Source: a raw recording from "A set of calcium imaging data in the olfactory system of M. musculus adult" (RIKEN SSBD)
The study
In vivo two-photon GCaMP imaging of the adult mouse olfactory system (sensory neuron cell bodies, their axon terminals in olfactory bulb glomeruli, and mitral/tufted cells), comparing activity during nasal airflow and during odors at several dilutions.

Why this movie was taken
It is one of many recordings, here field anterior1, trial 1, airflow rate 300 (probably mL/min); the same field was also filmed at rates 100 and 50. GCaMP (variant not recorded) is in olfactory sensory neuron axon terminals in glomeruli. Both panels show the same 509 x 509 µm field, 1.99 µm per pixel. Left: fluorescence (gray), fixed contrast, lightly smoothed. Right: dF/F against the 0-9 s mean, 4 µm blur: black no change, red +12%, yellow +32%, white +60% or more, blue -10%, cyan -20%. 104 frames, 0.429 s apart, 0.0-44.2 s, 3-frame running mean. Stimulus times are not recorded; onset near 13 s is only inferred from sampled trials of the series, and the offset is unknown. No motion or bleaching correction; detector offset not subtracted. Sniffs are not resolved; fast flicker or banding may be aliasing.

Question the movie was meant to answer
Does nasal airflow change calcium in these axon terminals, and if so where, when and in which direction?

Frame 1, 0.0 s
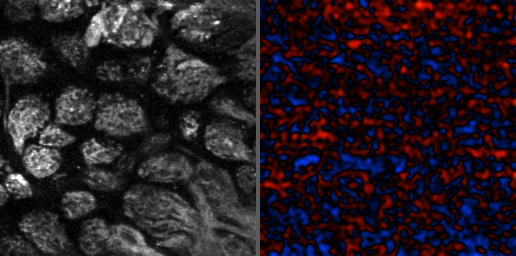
Olfactory sensory neurons send their axons from the nasal lining to the olfactory bulb, where they end in glomeruli, the rounded, densely packed territories roughly 40-130 µm across seen here. From other work, each glomerulus collects axons from neurons expressing one odorant receptor (PMC4111858), so each is a separate input channel onto mitral/tufted cells. The streaming fibres at one edge of the field (orientation is not given) are probably olfactory nerve fascicles running in to their targets. The dark gaps between glomeruli probably hold juxtaglomerular cells, which do not carry the sensor.

When spikes reach the terminals, calcium channels open, GCaMP brightens and glutamate is released; local inhibition can damp that calcium entry. These neurons also fire without odor, and in other work airflow alone evoked responses in the sensory axons of about half of glomeruli, with mechanosensitivity differing between receptor types (PMC13116878). The experiment asks which glomeruli airflow drives here, and whether upward or downward.

At present the terminals appear to be at rest. The dF/F signal is fine mottling that crosses glomerular borders, and no whole glomerulus stands out; its horizontal streaks follow scan lines, so they are not local activity. Brightness differences between glomeruli mix GCaMP level, axon density and resting calcium, so a bright glomerulus need not be an active one.

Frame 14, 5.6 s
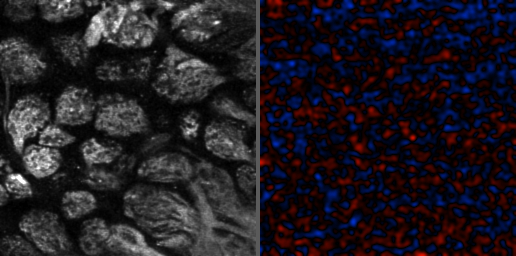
The sensory axon terminals remain at their resting level, and no glomerulus has a sustained calcium change over these 5.6 s. If airflow onset is near 13 s, as inferred, this is what baseline should look like: ordinary breathing and spontaneous firing, with no strong drive to any one receptor channel. Near 2.6 s dF/F dips slightly across much of the field, including the dark gaps between glomeruli, and recovers within a couple of seconds. A dip shared with regions poor in sensor is more likely a small focus or signal-level shift than terminals losing calcium together.

A few patches do overlap glomeruli. One small round glomerulus is faintly raised around 2.6-4.7 s, but its neighbours flicker both up and down by a similar amount, so this is not a response. It could be spontaneous or sniff-locked input sampled too slowly, or just noise. Glomerular outlines hold still, so a later rise or fall confined to one glomerulus can be compared with this baseline.

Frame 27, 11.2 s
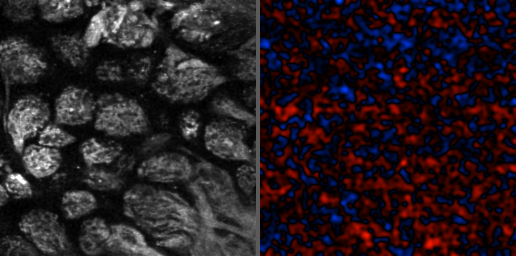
The sensory axon terminals are still at their pre-stimulus level, with no sustained glomerular rise before the inferred airflow onset near 13 s. Around 8.6 s several upper glomeruli rise faintly together, but by 9.4 s the signal is a broader band that also crosses the sensor-poor gaps, and by 10.3-11.2 s it has faded there while weak bands appear lower in the field. Shared inhalation-linked input is possible, but the spread into gaps and along scan lines points more to slow drift in signal or focus.

One small round glomerulus in the lower part of the field is the least random spot: a weak decrease partly overlaps it again and again, clearest at 7.3-9.4 s. Its terminals may be losing some spontaneous input or being presynaptically inhibited. If this is the glomerulus that looked raised earlier, it may simply be falling back below a baseline that included that rise. It is too weak and patchy to call a response.

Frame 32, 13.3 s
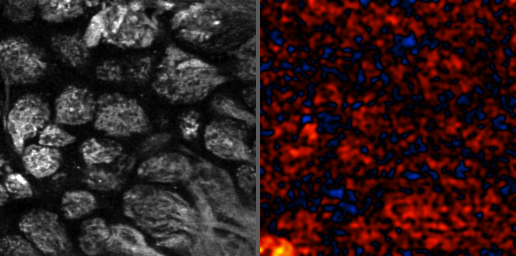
The sensory axons in one channel are now being driven: terminals in the dim glomerulus cut off at the field's corner, beside a large oval one, load with calcium, rising from baseline at 12.9 s to about +16% on average and +30% or more in their brightest part at 13.3 s. This is the first change clearly above the flicker, and it fits the inferred airflow onset near 13 s. The three-frame averaging blurs the exact start and probably understates the rise. Spikes arriving together from neurons sharing one receptor would produce this, whether through mechanical force or traces of odor in the air.

The large striated glomerulus beside the nerve fascicles also rises weakly, to about +5-7%, perhaps beginning a slower or weaker response. A fainter increase spreads across much of the field, gaps included, so part of it may be diffuse fluorescence or a focus change.

The small lower glomerulus I suspected of inhibition still loses a little signal along its upper rim, but on average it stays within 1% of rest, no more than its earlier flicker. It supports neither inhibition nor a tissue shift.

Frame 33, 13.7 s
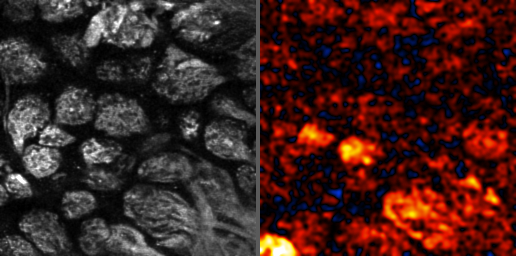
Airflow, if that is the stimulus, is now recruiting several receptor channels: calcium rises in separate groups of sensory terminals and stops at their glomerular borders. The corner glomerulus climbs to about +43% on average and +60% or more in its core. Two small mid-field glomeruli, only about +5% at 13.3 s, reach roughly +15-20% on average and +25-30% in their brightest parts, while a round one near the fascicles rises to about +9%. The striated glomerulus strengthens to about +13%, with parts above +20%, confirming that its earlier weak rise was the start of a response.

Close neighbours, including the bright round glomerulus just below this pair, stay near baseline. Such selectivity argues against a focus change and suggests that these inputs differ in sensitivity to force or trace odor. The corner channel leads by at most about one frame, perhaps through stronger drive or earlier exposure in the nose, though averaging blurs the delay; repeat trials of this field show the same lead.

Two small patches among the fascicles also brighten, probably active axons or partly hidden terminals. No glomerulus shows a convincing decrease; the small lower one stays near rest and loses signal only at its rim.

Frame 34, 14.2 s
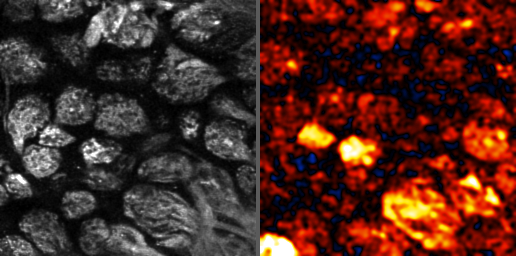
The responding sensory axons keep loading calcium, and the channels recruited at 13.7 s strengthen in place without spreading into their neighbours. The two small mid-field glomeruli climb to about +30-40% on average and +40-60% in their brightest parts, the striated one to roughly +23% overall and nearly +40% in its brightest parts, and the round one near the fascicles to about +15-25%. Continued firing would let calcium build up in this way, although slow GCaMP kinetics and averaging also stretch the rise. The corner glomerulus is at the display ceiling, so its peak is hidden.

Among the fascicles, the two patches reach about +45-60% at their brightest, and a weaker mesh now joins them to fibres nearby. They are probably parts of one glomerulus partly covered by nerve, though active axons remain possible. A small glomerulus at the adjacent edge also rises, to about +12%.

The bright round glomerulus below the mid-field pair slips the other way, from about +5% at 13.3 s to near zero, while its neighbours climb. This may be the start of a decrease but is still too small to call. The small lower glomerulus now rises by about 4%, which argues against inhibition there.

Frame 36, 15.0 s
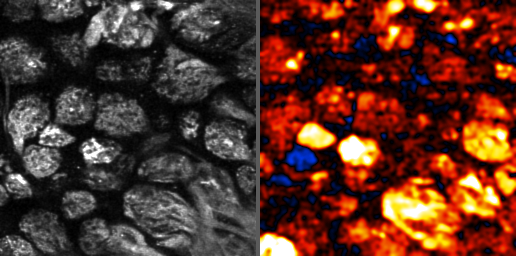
Airflow, if that is the stimulus, now appears to push one receptor channel down while others keep rising. In the bright round glomerulus just below the mid-field pair, terminal calcium slides from about +5% at 13.3 s to about -6% across its core by 15.0 s, as patches merge into a decrease that fills most of its outline. A tissue shift should give paired gains and losses at the rims, and sideways movement here is only about 0.1 µm, so a real calcium drop is more likely, though local focus change remains possible. The neurons may be firing less, or local interneurons may be inhibiting their terminals through GABA-B or D2 receptors. In other work most GABA-B inhibition of these terminals stays within a glomerulus (PMC7335155), so spread from active neighbours is the weaker guess; other neighbours rise weakly.

A second bright glomerulus, beside this one at the field margin, begins to lose signal along its upper side, too little yet to call. The small lower glomerulus rises to about +9%, so it is mildly excited rather than inhibited.

The excited channels still build: the round glomerulus near the fascicles reaches about +30-45%, the striated one nears the ceiling in its core, and the adjacent edge glomerulus climbs to roughly +27-40%.

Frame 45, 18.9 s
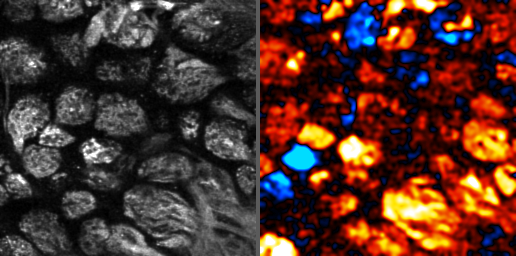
Airflow, if that is the stimulus, is now holding some receptor channels up and at least two down. In the round glomerulus below the mid-field pair, calcium falls across the whole outline, reaching the display floor of about -20% by 17.2 s and staying there. The bright glomerulus beside it at the field margin follows more slowly, to about -12% on average and the floor in parts. Falls this large mean the terminals had ongoing calcium entry to lose, through spontaneous or breathing-driven firing. Less firing or presynaptic inhibition could explain them; this signal cannot separate the two. The small lower glomerulus is mildly excited, at about +12%.

At the upper edge, losses sit directly beside gains within the same complex glomeruli. Sideways movement there stays near 0.1 µm and repeat trials reproduce the pattern, so opposite responses in adjoining channels are likelier than slow tissue movement, although a focus shift locked to the airflow is not excluded.

The excited terminals plateau and then sag. The upper mid-field glomerulus eases from about +47% to +33%; its partner and the corner glomerulus, partly hidden by the display ceiling, lose about a quarter of their extra raw fluorescence, and the striated one less. Adaptation in the nose or feedback inhibition could do this.

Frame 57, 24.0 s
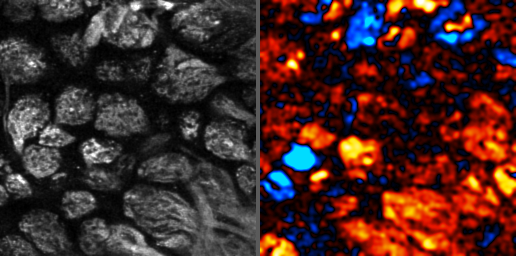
The sensory axons hold the same signs until about 23 s, with a slow sag in the excited channels, and then the drive to those channels appears to drop. By 24.0 s terminal calcium falls together in the corner glomerulus (from near the ceiling to about +23%, +38% at its brightest), the striated one (to roughly +15-25%), the brighter mid-field one (to about +30-40%) and the round one near the fascicles (to about +15%). Such a shared fall after a long plateau suggests that airflow stopped near 23-24 s, rather than channel-by-channel adaptation. Calcium extrusion and GCaMP unbinding would then set the decay. A slight field-wide dip adds to it but is much too small to explain it.

The suppressed round glomerulus stays at the display floor, so any early recovery is hidden, while the one beside it at the field margin holds near -12%. Suppression therefore outlasts the start of the excitatory decay, perhaps through slow presynaptic inhibition or slow return of firing. At the upper edge some gains start down with the excited channels, one from about +26% to +17%, while the adjoining loss holds near -12%. That is how opposite responses would behave, and it weighs against simple tissue movement.

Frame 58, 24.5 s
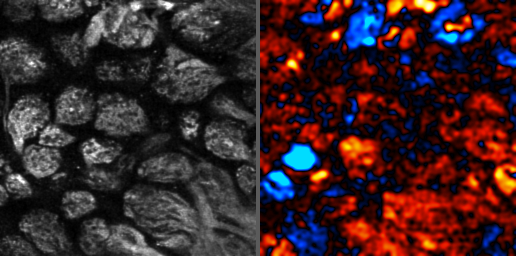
The excited terminals keep clearing calcium after their drive fell. In one frame the striated glomerulus drops to about +9-14%, the brighter mid-field one to roughly +17-25%, its partner to near +8%, and the corner one to about +11-19%. This rapid, shared loss supports an airflow stop near 23-24 s, with calcium extrusion and sensor unbinding probably setting the fall, though averaging blurs its rate.

The edge glomerulus falls with them, from about +30% at 23.6 s to +20% on average, but keeps a crescent above +30%. Its terminals share the loss of drive, while the crescent could be slower offset, lingering firing or a small focus change; sideways movement there is too small to measure.

The two suppressed glomeruli have not visibly recovered. The large oval glomerulus beside the corner one now dips by about 3% on average and 7% or more in patches across its interior. This could be an undershoot or late inhibition of its terminals, but the field also darkens slightly, so one frame is not enough to call it a response.

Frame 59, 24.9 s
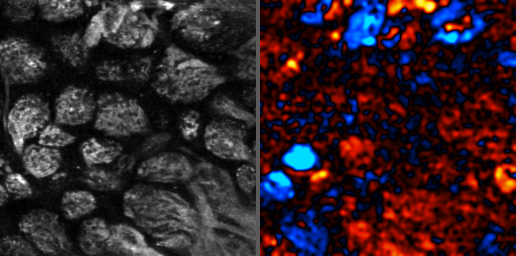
The excited terminals have now cleared most of their extra calcium, and the fall is slowing as they near rest. The striated glomerulus is down to roughly +6-9%, the brighter mid-field one to about +9-14%, and the corner one to about +5-12%. Channels that had very different plateaus are converging within about 2 s, as expected if firing stopped in all of them and calcium extrusion plus GCaMP unbinding set the tail.

Suppression follows a different clock. The round glomerulus is still at the display floor and the one beside it at the field margin remains near -14%. The large oval glomerulus beside the corner one now shows a more continuous dip, about 4% on average and 8% or more in parts, that largely follows its outline, making a real offset decrease more likely, although averaging means these two frames share data.

The edge glomerulus has lost about half of its rise and stands near +16%, with only its crescent still close to +30%. Most of its terminals therefore share the loss of drive, and the crescent may be a slower remainder or a focus effect.

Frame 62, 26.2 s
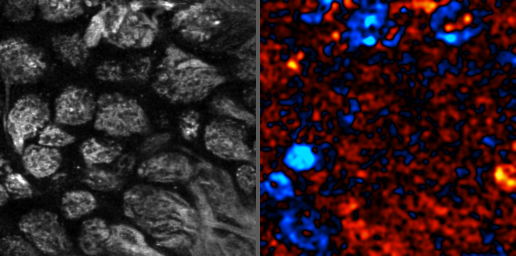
The excited sensory terminals have essentially finished clearing their stimulus calcium. By 26.2 s the brighter mid-field glomerulus is at about +4% and the striated one no longer stands out from a faint rise that also crosses gaps and fascicles. The corner channel likewise fades to near that level. With the last of this decay spread over 1-2 s, extrusion and sensor unbinding remain the likely limits in these channels. The edge glomerulus is the exception: after its fast fall it stays near +18%, as lingering calcium or a focus change might leave it.

The suppressed terminals are now starting to regain calcium. In the round glomerulus the floor-level area shrinks from its rim inward, while the one beside it at the field margin lifts from about -14% to -10%. Spontaneous input is probably returning, or presynaptic inhibition is wearing off, more slowly than excitation ended.

The large oval glomerulus keeps its dip of about 4%, strongest as a ring around a near-baseline centre. Repeat trials of this field dip here at the same time, so a brief offset decrease or undershoot is likelier than a tissue shift. Most upper-edge gains have faded with the excited channels, and one of the adjoining losses has begun to ease with the suppressed ones, as opposite responses would.

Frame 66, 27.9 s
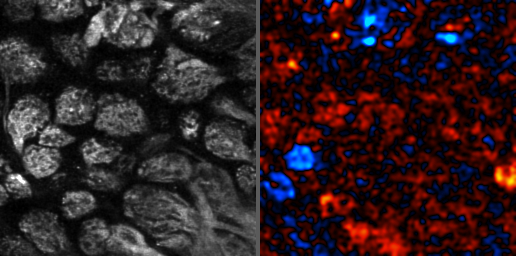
The suppressed terminals keep regaining calcium while the excited channels stay at rest. In the round glomerulus the decrease eases steadily from the display floor to about -10-13%, lifting across its whole outline as the glomerulus holds its place. The one beside it at the field margin recovers too, from about -10% to -6%. This gradual, shared return, several seconds after excitation began to fall, fits ongoing spontaneous or breathing-driven firing coming back, or presynaptic inhibition fading.

The large oval glomerulus's dip shrinks to scattered patches close to flicker, averaging less than 1%. It lasted only a few seconds, much shorter than the loss in the round glomerulus, so a brief undershoot fits.

A new gain of about +20% builds on one rim of the small lower glomerulus beside that oval one, but does not fill it. The tissue here has moved sideways by about 0.3 µm, so slight movement is likelier than a late response. At the upper edge one loss eases along with the suppressed channels while a narrower one persists. The edge glomerulus holds near +16%.

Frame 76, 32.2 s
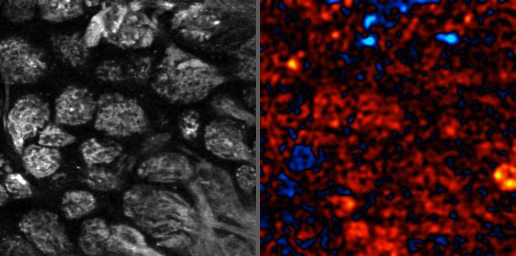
The suppressed terminals keep regaining calcium, and both channels are now close to rest. In the round glomerulus the decrease eases to about -3% on average and -6% in parts by 32.2 s, while in the bright one beside it at the field margin it shrinks to weak patches and averages about -1%. The margin channel gets there somewhat sooner, but both take several seconds. A faint field-wide rise probably adds a few percent. Excitation cleared in about 2 s, so GCaMP kinetics alone cannot explain this lag. Slowly returning spontaneous firing is a plausible cause; prolonged presynaptic inhibition is not excluded.

The rim gain on the small lower glomerulus shifts from one side to the other, which fits slow, slight tissue movement. The edge glomerulus's crescent now looks closer to a ring, about +17% on average and +30% in its brightest parts. Sideways movement there remains below 0.1 µm, so a focus change or lingering terminal calcium explains it better.

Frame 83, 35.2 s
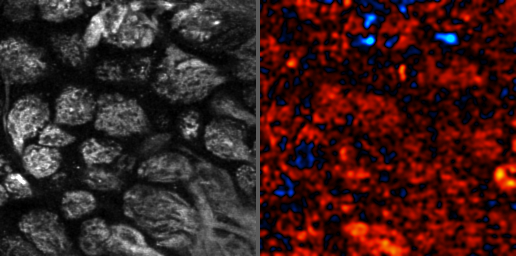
The suppressed terminals have almost finished recovering, but the last part is slow and uneven. In the round glomerulus the core wavers between about -3% and -5% near 33.0-33.5 s, then reaches about -2% by 35.2 s, with only weak, broken patches near -5% left. A waver this small is within its resting scatter, so it is not renewed inhibition. The bright glomerulus beside it at the field margin is back at baseline on average, with only weak loss along one side.

A slow rise builds to about +12% on average and +20% in the brightest parts of the bright elongated glomerulus at the field border near the fascicles, which was moderately excited during the inferred airflow and then fell back. Late spontaneous firing is possible, but the rise also reaches its round neighbour, and a faint increase covers much of the field, so I favour focus drift over a new single-channel response.

The small lower glomerulus's rim gain fades. The edge glomerulus keeps about +14% with an uneven rim; with no measurable sideways movement there, focus change or leftover calcium remains likelier.

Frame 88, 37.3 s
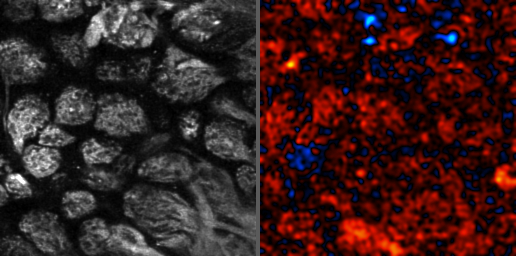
The sensory terminals stay close to rest, and no new channel is recruited, but the suppressed round glomerulus has not fully recovered. Its weak decrease fills in from a broken ring to a patch covering most of its outline, at about -3-4% and up to -6% in parts by 37.3 s. The change from 35.2 s is within its resting scatter. Its spontaneous input may still be slightly below the pre-airflow level. The faint field-wide rise also weakens over these 2 s, which could unmask a leftover deficit rather than signal renewed inhibition. The glomerulus beside it at the field margin now sits about 4% above baseline, like most of the field, so its suppression is over.

The elongated glomerulus at the field border and its round neighbour hold their shared rise at about +11% on average, and a narrow loss at the upper edge persists. Without decay, these look more like focus drift or displacement than calcium transients, while the edge glomerulus slips slowly to about +11%. A tiny spot in a large glomerulus far from the fascicles strengthens to about +30%. It was driven during the inferred airflow, so its axons or a small neighbouring terminal field may still be active, but it is too local to be a whole-channel response.

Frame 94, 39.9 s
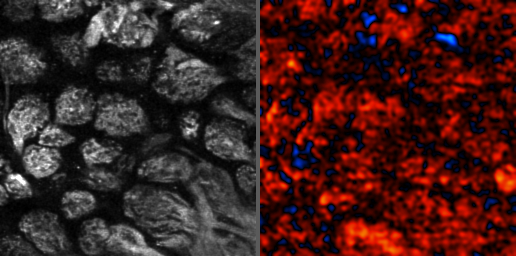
The terminals of the suppressed round glomerulus move closer to rest, though probably less than their signal suggests. Their weak decrease still covers most of the outline at 37.8 s, starts breaking up from 38.2-38.6 s, and by 39.9 s averages about zero, with a small patch near -5% surrounded by weak gains. The faint field-wide rise strengthens again from about 39 s, in gaps as well as glomeruli, so a common signal or focus shift is probably lifting this channel too. It still sits below most neighbours, consistent with a small remaining deficit in spontaneous input, but uneven drift could do the same. The other suppressed glomerulus, at the field margin, shows no deficit at all.

No receptor channel is newly recruited. In the small lower glomerulus, a gain of about 10% over its upper half faces weaker change below and a faint loss at its lower edge, as slight displacement or uneven focus would give. The edge glomerulus and the elongated one at the field border hold gains of about +13%, while the tiny bright spot weakens to about +25% at its peak.

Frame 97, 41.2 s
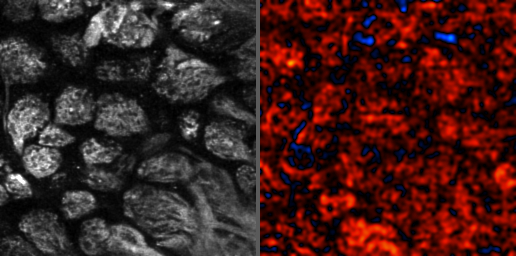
The sensory terminals stay near rest, with no newly recruited receptor channel, and the suppressed round glomerulus now averages about its pre-airflow level. What remains is a broken ring, about -5% in parts and strongest near its upper rim, around a near-baseline centre. A thin gain now follows the lower rim, and a narrow gain-loss pair lies just above it. The tissue around it has moved sideways by up to about 0.5 µm since the start, so displacement probably contributes to this residue, and it is weak evidence for spontaneous firing still being reduced. That caution doesn't extend to the earlier decrease, which filled the whole outline and was several times larger while the tissue had hardly moved.

In the small lower glomerulus, the upper-rim gain spreads over much of the upper half at about +10%. Because the faint field-wide rise persists and the elongated glomerulus at the field border stays raised without a clear decay, drift is likelier than rebound firing. The tiny bright spot strengthens briefly and eases again without recruiting its whole glomerulus.

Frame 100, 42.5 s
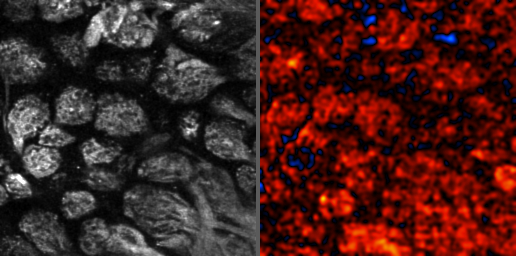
The sensory terminals remain near rest, and no channel shows a response like those during the inferred airflow. Instead, the field as a whole drifts up slightly: at 42.1-42.5 s, two adjacent large glomeruli in mid-field sit near +7%, one of them rising from about +4%, with similar gains at the upper edge and over the striated glomerulus and fascicles. Shared breathing-linked input is possible, but the fascicles rise too. The unsubtracted detector offset also mutes dF/F in dim gaps, so even a common signal change would appear to follow glomerular outlines.

The suppressed round glomerulus averages about zero, a few percent below the drifting field, and keeps a broken ring near -5% inside its outline. That leaves room for a small lasting loss of spontaneous input, though the gain-loss pair just above it points to displacement.

The small lower glomerulus's gain now covers most of it, at about +10%, with one spot near +30% at its rim. Uneven drift remains likelier than rebound firing.

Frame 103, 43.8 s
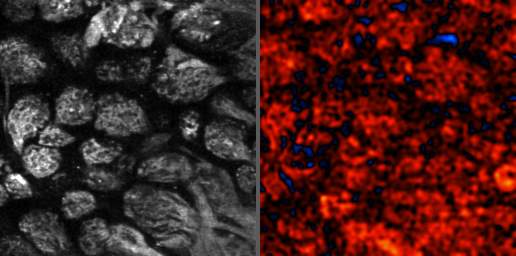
The sensory terminals end the recording near rest, and the shared rise at 42.5 s does not grow into a response. It fades over about 1 s in one of the two adjacent mid-field glomeruli and holds in the other, while patchy gains persist elsewhere, including over the fascicles. A brief, weak change like this, without clear channel selectivity, fits signal or focus drift better than renewed firing.

In the suppressed round glomerulus, the broken ring gives way to weak loss in parts of its upper rim, while a gain of about 5% follows the lower rim. Its average is slightly above baseline, so this pattern favours displacement over a lasting loss of spontaneous input. The small lower glomerulus keeps its gain of about +9% without growing further. The edge glomerulus still holds its ring, about +13% on average and +20% at its brightest, so focus change or leftover calcium remains possible there.

The convincing responses therefore remain the selective excitation and the whole-glomerulus suppression during the inferred airflow, both largely reversible.

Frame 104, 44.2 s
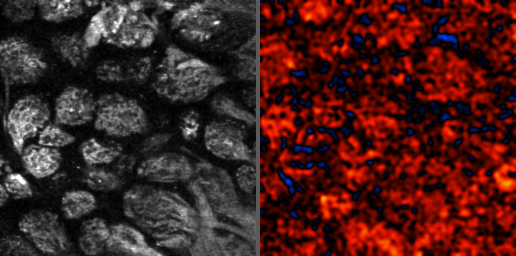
The sensory terminals did not visibly change in this last step: the channels that airflow appeared to excite stay near rest, and none is newly recruited. The scattered weak losses that appear cross glomeruli and gaps alike and are no larger than earlier flicker.

In the suppressed round glomerulus, the leftover loss thins to short streaks, running partly along scan lines, and its average is slightly above baseline. That gives no support for a lasting drop in spontaneous input. The edge glomerulus's ring stays near +13%, about +20% in its brightest parts, and opens beside a small loss on its outer side. Sideways movement there stays near 0.1 µm, so focus change or leftover calcium remains likelier.

The axons therefore end close to where they began. In this single trial, the inferred airflow raised calcium in a subset of channels and lowered it clearly in two neighbouring ones, with slower recovery from suppression. It can't tell mechanical drive from trace odor, or reduced firing from presynaptic inhibition.

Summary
Olfactory sensory axons end in glomeruli, and other work shows that each glomerulus collects axons from neurons sharing one odorant receptor (PMC4111858). Spikes open calcium channels in the terminals and brighten GCaMP; reduced firing or presynaptic inhibition lowers the signal. Until about 12.9 s the terminals stayed at rest. Calcium then rose first in the corner glomerulus, and by 13.7-14.2 s in two small mid-field glomeruli, the striated glomerulus and a round one near the fascicles, reaching about +30% to +60% or more. The excited channels sagged slowly, then fell together from about 23-24 s and mostly cleared within about 2 s, probably because airflow stopped. Two neighbouring channels went the other way. In the round glomerulus below the mid-field pair calcium began falling around 14 s, reached -20% or lower by 17.2 s, and recovered gradually from about 26 s to within roughly 3-6% of baseline by 32.2 s. The bright one beside it at the field margin fell more slowly, to about -13%, and recovered by about 32 s. Small later changes could not be separated from displacement or drift, and the terminals ended near rest.

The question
The movie answers it in large part. Calcium clearly changes at the inferred airflow onset, in both directions and only in some glomeruli. The 0.0 s frame shows no organized response, 14.2 s shows selective excitation, and 24.9 s shows excitation nearly cleared while the round glomerulus is still suppressed; 44.2 s shows near-complete return. Two repeat trials at this flow give the same excited and suppressed channels with the same timing. The adjoining gains and losses at the upper edge also repeat, without measurable sideways movement, but a focus shift there is not excluded. Stimulus times are inferred, so the link to airflow rests on timing. The movie cannot separate mechanical drive from trace odor.

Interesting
1. Closely neighbouring channels respond with opposite signs. The suppressed neurons may fire less, or inhibition may act on their terminals. In other work GABA-B inhibition here is largely within a glomerulus (PMC7335155), and in single trials at rates 100 and 50 the round glomerulus stayed down after excitation had largely faded, so inhibition from active neighbours looks less likely. I am confident of the opposite signs, not the cause. Imaging these neurons' cell bodies, and blocking GABA-B and D2 receptors in the bulb while imaging their terminals, would separate the two.

2. Suppression recovers over several seconds, while most excitation clears in about 2 s. GCaMP kinetics alone cannot explain this; slowly returning spontaneous firing could. I am confident of the lag, which repeats across trials. Motion-corrected repeats with recorded valve and breathing times would test its cause.

3. Excited channels sag during the stimulus: the corner glomerulus and both mid-field ones lose about a quarter of their extra fluorescence by 18.9 s, partly hidden by the display ceiling. At rates 100 and 50 most of the excitation in these channels is gone by then, so lasting drive seems to need strong flow. Adaptation in the nose or feedback inhibition could do this. I am moderately sure, with one trial at each lower flow. The corner channel also leads by at most one frame. Faster imaging across the three flow rates, with odor-filtered air, would test both.

